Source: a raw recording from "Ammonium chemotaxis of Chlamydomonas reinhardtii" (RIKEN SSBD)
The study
Petri dish assays of how this swimming green alga responds to ammonium gradients, using wild-type strains, motility, phototaxis and ammonium-transport mutants and AGG1 transgenic lines.

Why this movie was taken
It is one of three similar files comparing CC-124 (agg1-, left column) with CC-125 (wild-type AGG1, right column), going by handwritten tags, grown autotrophically and assayed without acetate. Four dishes (2 rows of 2) are photographed from above. By the published protocol, cells at 10^6/ml lie in ammonium-free liquid about 2 mm deep under even white light, with one agarose block holding 21 mM NH4Cl and one holding none. Every dish has blocks at left and right; which holds ammonium is not marked, and any difference between rows is unrecorded. Green is the algae's own pigment and reflects local cell density, from movement or growth; single cells are not resolved. Frames 1, 2, 3, 5 and 9 are photos at 0.0 (setup), 4.0, 6.1, 11.6 and 23.4 h; the others are black. Scale about 240 µm/pixel. Dishes were cropped, centred, rescaled and tiled, so small shifts remain; exposure, tint and glare vary.

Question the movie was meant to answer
How does the distribution of cells in each dish change over about a day with the two blocks present, and does it differ between the strains?

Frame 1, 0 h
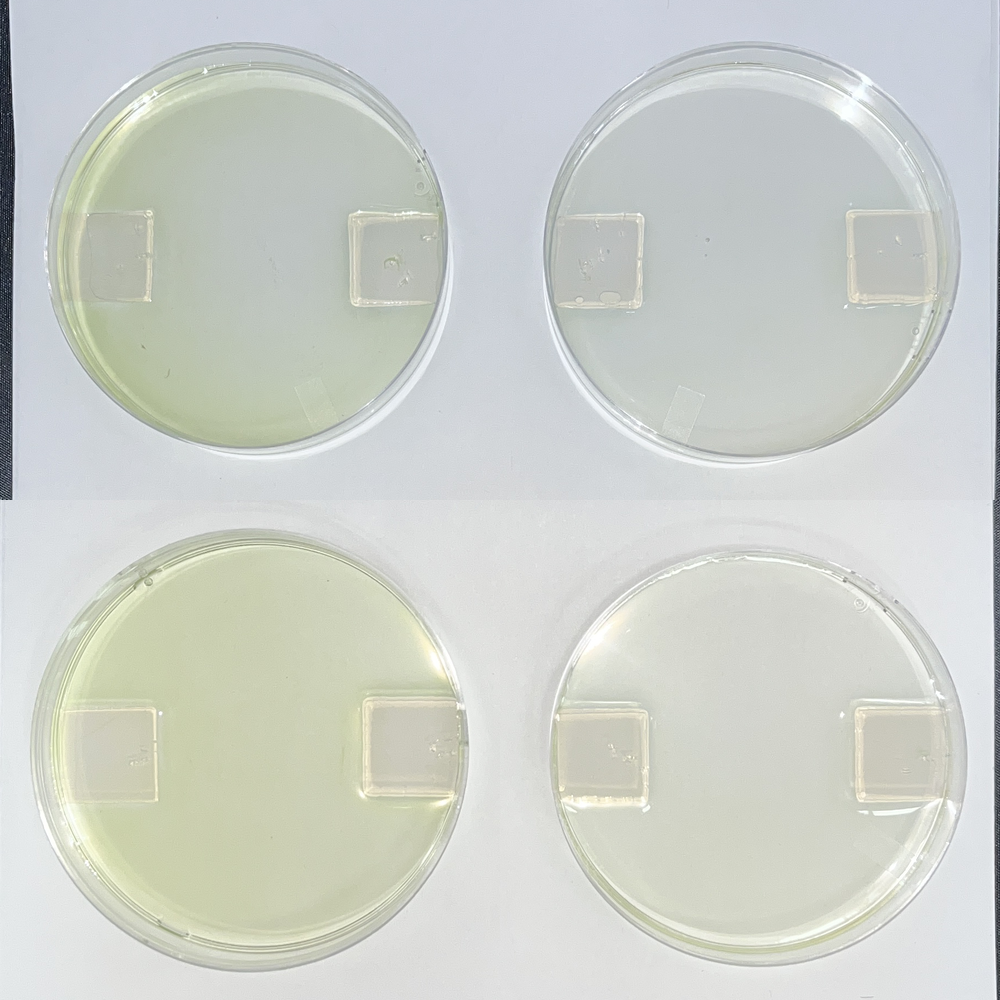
Each dish holds a thin layer of *Chlamydomonas reinhardtii*, a biflagellate alga that steers by adjusting the beat of its two flagella. Its eyespot guides it in light, and the assay asks whether ammonium, a preferred nitrogen source, also directs it. Both strains are known to carry nit1 and nit2 mutations that prevent growth on nitrate. They differ at AGG1; in other work, agg1- CC-124 swims away from directional light more strongly than CC-125. Without acetate, photosynthesis must supply the cells' carbon.

Ammonium leaving one block should spread only millimetres to about a centimetre over several hours, so almost no gradient should exist yet. Cells swimming at roughly 100 µm/s could cross a dish in well under an hour.

The populations already differ. CC-124 tints its liquid broadly, more deeply toward the left and lower-left wall in the upper dish and more evenly in the lower one. CC-125 is also dispersed, but gives its open liquid only about a third of that tint, with faint green along the lower rim, clearest in the lower dish. Even with the rim included, the CC-125 dishes hold much less pigment, so fewer cells or paler cells explain the difference better than gathering at the wall; the green edge may be partly a thicker line of sight through the liquid there. Neither strain forms a distinct halo around a block, so these asymmetries are a starting bias, not evidence of chemotaxis.

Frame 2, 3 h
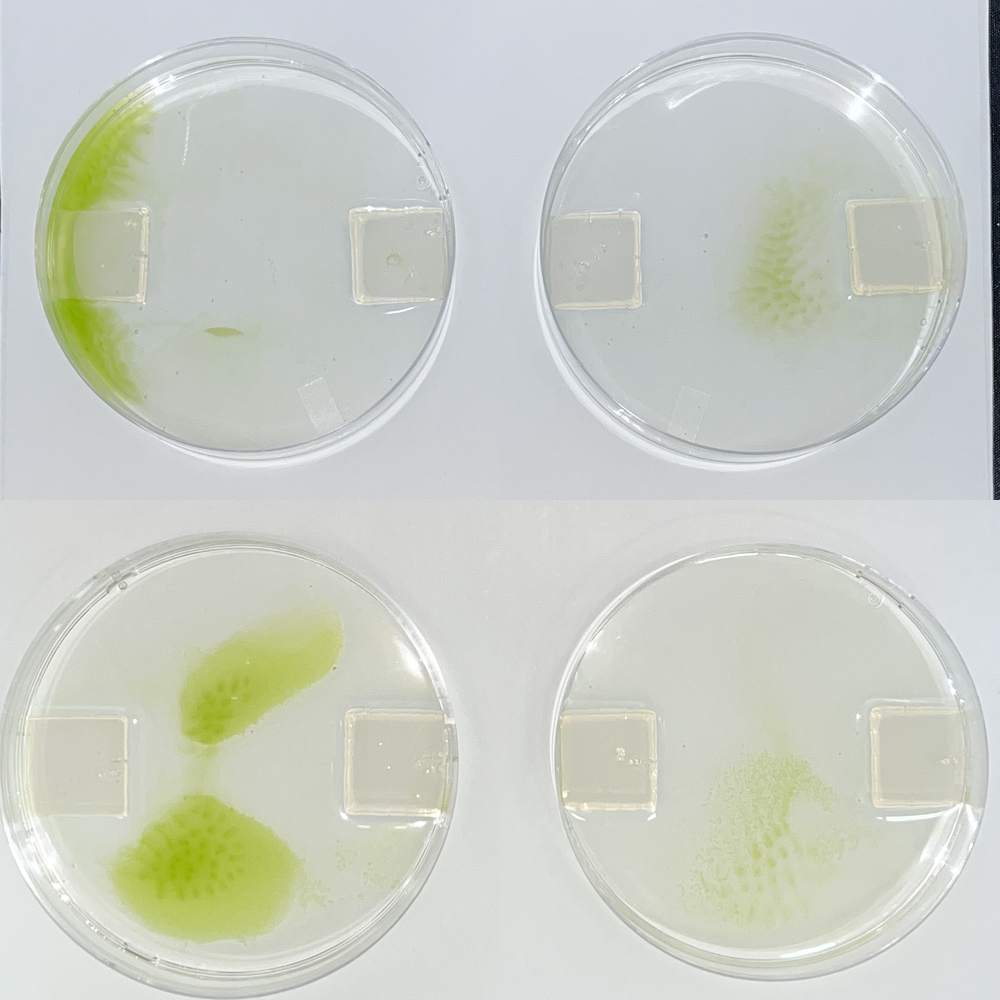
CC-124 has gathered from dispersed suspension into dense swarms, drawing at least half of the pigment out of the open liquid. Such clearing within 4 h points to swimming more than growth. CC-125 has only begun to gather: paler, looser patches have formed, but its open liquid keeps most of its faint starting tint. In the upper dish, CC-124 packs against the left wall, beside and behind the block, with a small stray patch in the open liquid. In the lower dish, it forms two compact swarms between the blocks. Upper CC-125's patch lies between mid-dish and the right block, about 15 mm short of it; lower CC-125's lies mid-dish, on the lower side. Fewer suspended cells could still explain the paleness.

The dark spots within the mid-dish swarms, about 3 mm apart, are probably bioconvection plumes, in which upward-swimming cells crowd near the surface and sink together, implying that many are still motile. Upper CC-124's inner fringe also frays into fingers, probably the same overturning at its edge.

Ammonium is not clearly steering them: same-strain dishes disagree, several swarms lie far from both blocks, and upper CC-124 spares the left block's inner face. Light, convection or cell–cell shading probably dominates.

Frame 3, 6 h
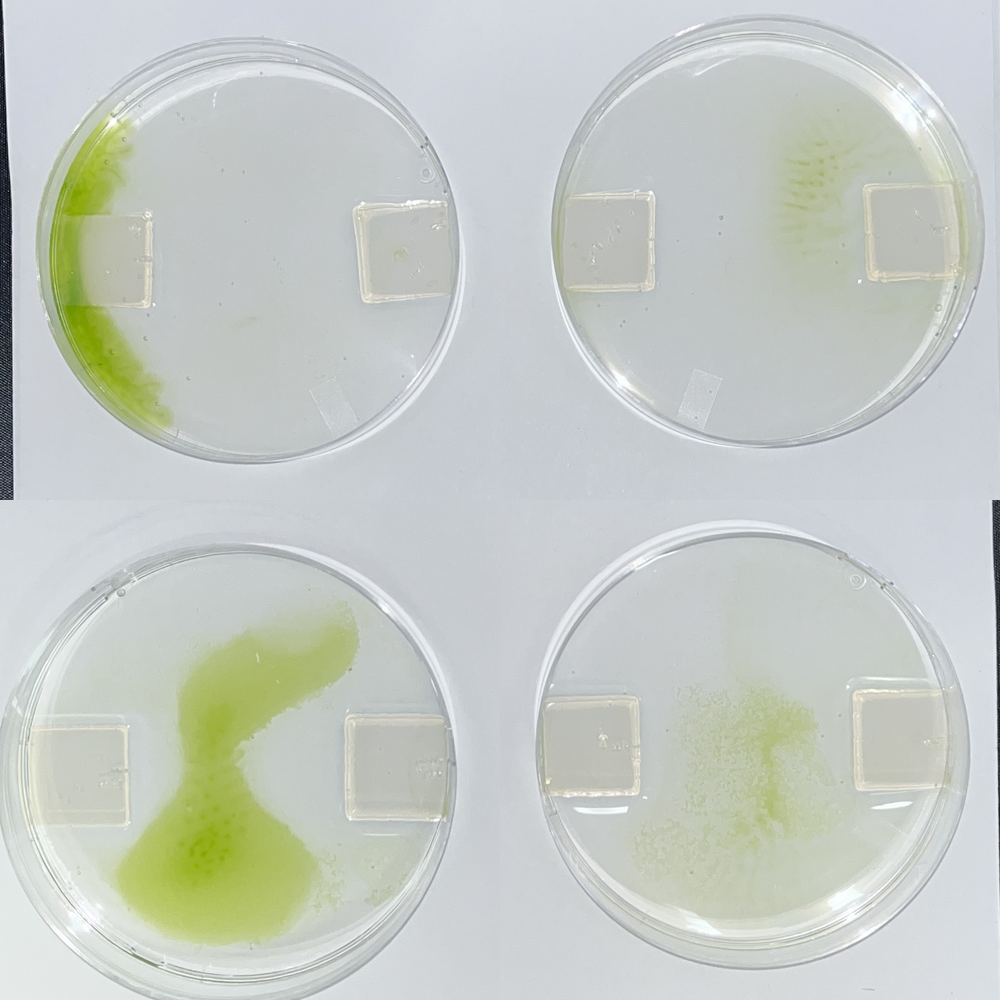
Swimming and bioconvection are still reshaping the swarms: pigment totals hardly change over these two hours, so cells are being moved around, with little growth. In lower CC-124, the two swarms join through a broad neck where only a faint strand ran before. Plume spots persist in the lower mass and neck but fade from the upper lobe, so overturning has probably weakened there. Upper CC-124 remains packed against the left wall and thickens behind the block, while its stray patch almost disappears, its cells having probably swum off or been carried away.

CC-125 stays paler. Its upper patch travels about 15 mm, still with rows of plumes, and most of that is sideways toward the far rim, past the right block's inner face; it comes only about 5 mm closer to the block. Thin green bands also show in the gaps between both blocks and the wall. Its lower patch shifts toward mid-dish and gains a denser streak; the surrounding granular cells may be clumped or settled.

Ammonium could now reach roughly a centimetre from its block, but the upper CC-125 path runs mainly along the block, cells collect behind both blocks, and lower CC-125 forms no matching accumulation. Neither strain shows consistent chemotaxis yet.

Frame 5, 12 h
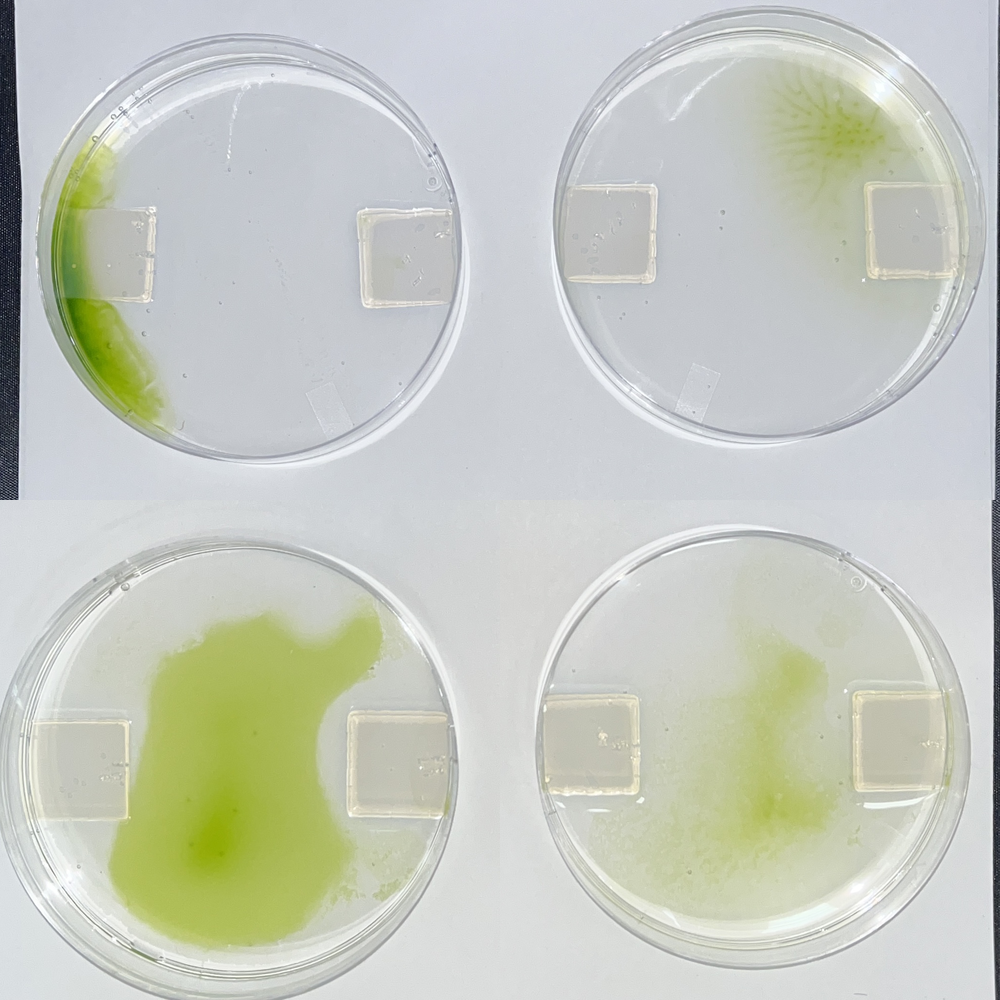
Both lower populations have gained pigment, by roughly 60% since 6.1 h, while neither upper dish shows a comparable rise. New cells, or more chlorophyll per cell, must now add to redistribution. Lower CC-124 has spread from two lobes and a neck into one broad sheet between the blocks, which deepens in tint as it covers about 60% more area, where spreading alone would dilute it. Its plume spots are almost gone, leaving a single dense core, so organised overturning has weakened, perhaps because cells settled or swim less. Its edge nears the left block but curves around the right, which could mean avoidance or just be a relic of the neck. Upper CC-124 stays on the left wall, thinning at its upper end and deepening behind and below the block.

Upper CC-125 is still motile and finishes gathering: its open liquid is now almost clear, and its plumes form branching lines converging on a denser centre. That centre has moved about 11 mm farther toward the far rim while staying 10–11 mm from the right block, which weakens the case for a response to it. Lower CC-125 resolves into two linked patches as its granular field blurs, perhaps through resuspension.

Ammonium could now reach 1–2 cm, farther with convective mixing, and might feed the lower dishes, yet same-strain dishes still disagree in where cells go.

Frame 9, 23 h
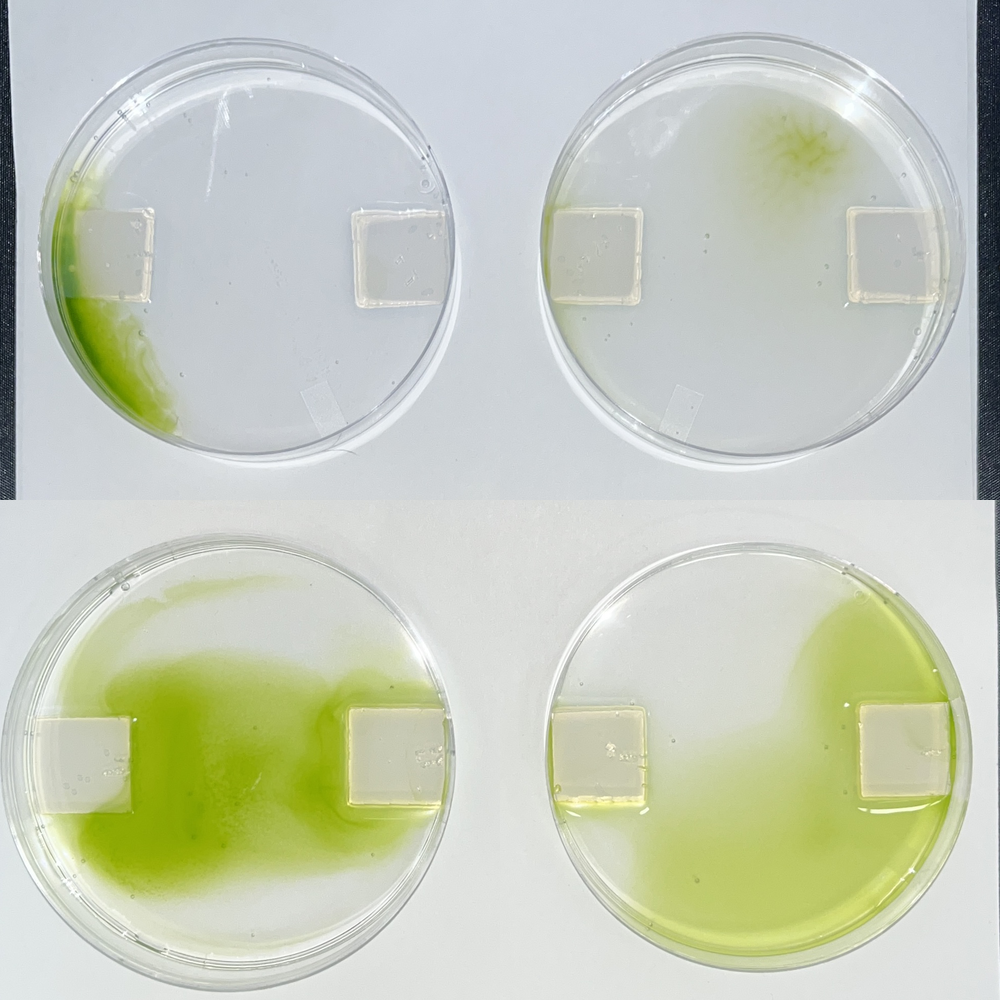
Lower CC-125 changes most: its loose patches become a smooth green suspension that fills the lower half, climbs the right wall and surrounds the right block. Its total pigment rises about 2.5-fold, too much for migration or resuspension alone, so cells have probably multiplied or made more chlorophyll. Diffusing ammonium could feed these nitrate-incapable cells. Some also crowd into the gap behind the left block and along its lower edge.

Lower CC-124 also gains at least half as much pigment again. It withdraws from its upper lobe and lower margin and spreads sideways into a band joining the blocks, wrapping the right block while staying densest against the left one. This weakens my earlier suggestion that it avoided the right block. The curved streamers probably record flow as well as swimming.

Upper CC-124 still hugs the left wall, shedding wisps inward, with no measurable gain, though its densest part could hide some. Upper CC-125 also gains nothing overall: its dense patch shrinks to a branching plume cluster, so some cells still swim, and backs about 5 mm away from the right block, while faint tint returns to the open liquid and a green band packs the gap behind the left block.

Both lower populations now touch both blocks, so neither block is clearly preferred, and the upper dishes disagree. Neither consistent chemotaxis nor a reliable strain difference emerges.

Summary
*Chlamydomonas* cells swim with two flagella, steer by light through the eyespot, and may sense ammonium, a nitrogen source these nitrate-incapable strains can use. Swimming can redistribute them across a dish faster than ammonium diffuses. At 0 h, both strains were dispersed, CC-125 with about a third of CC-124's tint. By 4.0 h, CC-124 had gathered densely, at the left wall in the upper dish and in two swarms in the lower, while CC-125 had formed faint patches in still-tinted liquid; dark spots about 3 mm apart in the mid-dish swarms were probably bioconvection plumes. At 6.1 h, lower CC-124's two swarms had joined, and upper CC-125 had moved about 15 mm, mostly toward the far rim. By 11.6 h, lower CC-124 formed a broad sheet with few plumes, and upper CC-125 converged in branching lines. At 23.4 h, lower CC-124 bridged both blocks, densest at the left, and lower CC-125 became a broad, deeper-green suspension. Swimming and flow best explain changes to 6.1 h, when pigment totals were steady. After that, both lower dishes gained pigment, about fourfold in CC-125 and at least 2.5-fold in CC-124, probably by growth or greening; the upper dishes showed no clear gain and stayed mostly localised.

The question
The movie answers this partly. It clearly shows dispersed cells gathering into swarms, sooner in CC-124, then merging, drifting or spreading through 23.4 h. It does not show consistent ammonium chemotaxis: upper CC-124 stays at the left wall, upper CC-125 moves past and then away from the right block, and the lower populations end up touching both blocks. The ammonium block is unmarked, so even contact cannot be called attraction. In other work, CC-125 in narrow lanes gathers at an ammonium source, peaking near 6 h, and phototaxis-defective strains still do so (PMC11621555), but that assay differs from this one. CC-124 starts denser here, whereas in the two sister assays CC-125 starts about equal or deeper, so loading varies. With two discordant dishes per strain, the movie establishes no strain difference in the ammonium response and no AGG1 effect.

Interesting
1. Plumes largely vanish from lower CC-124 by 11.6 h but persist in upper CC-125 at 23.4 h. Lower CC-124 may have lost upward swimming, or its cells may have settled. Confidence in the pattern is high, in the cause low. Side-view imaging and single-cell tracking would separate these.

2. Lower CC-125 looks granular at 4.0–6.1 h and smooth by 23.4 h. Clumped or settled cells may have dispersed and resumed swimming, or new growth may have masked them. Confidence is moderate that texture changed, low on cause. Microscopy of sampled patches, with cell counts, would test it.

3. Pigment rises only in the lower dishes, so an unrecorded row condition, perhaps nitrogen supply, may outweigh strain. One sister assay (6/8/2022) repeats this row pattern; the other (7/11/2022) does not, as both CC-125 dishes gain and both CC-124 dishes pack at a wall without clear gain. Confidence is high in the contrast, low in its cause. Randomised, replicated dishes with no-ammonium controls, swapped blocks, matched counts, measured light and timed ammonium assays would test it.

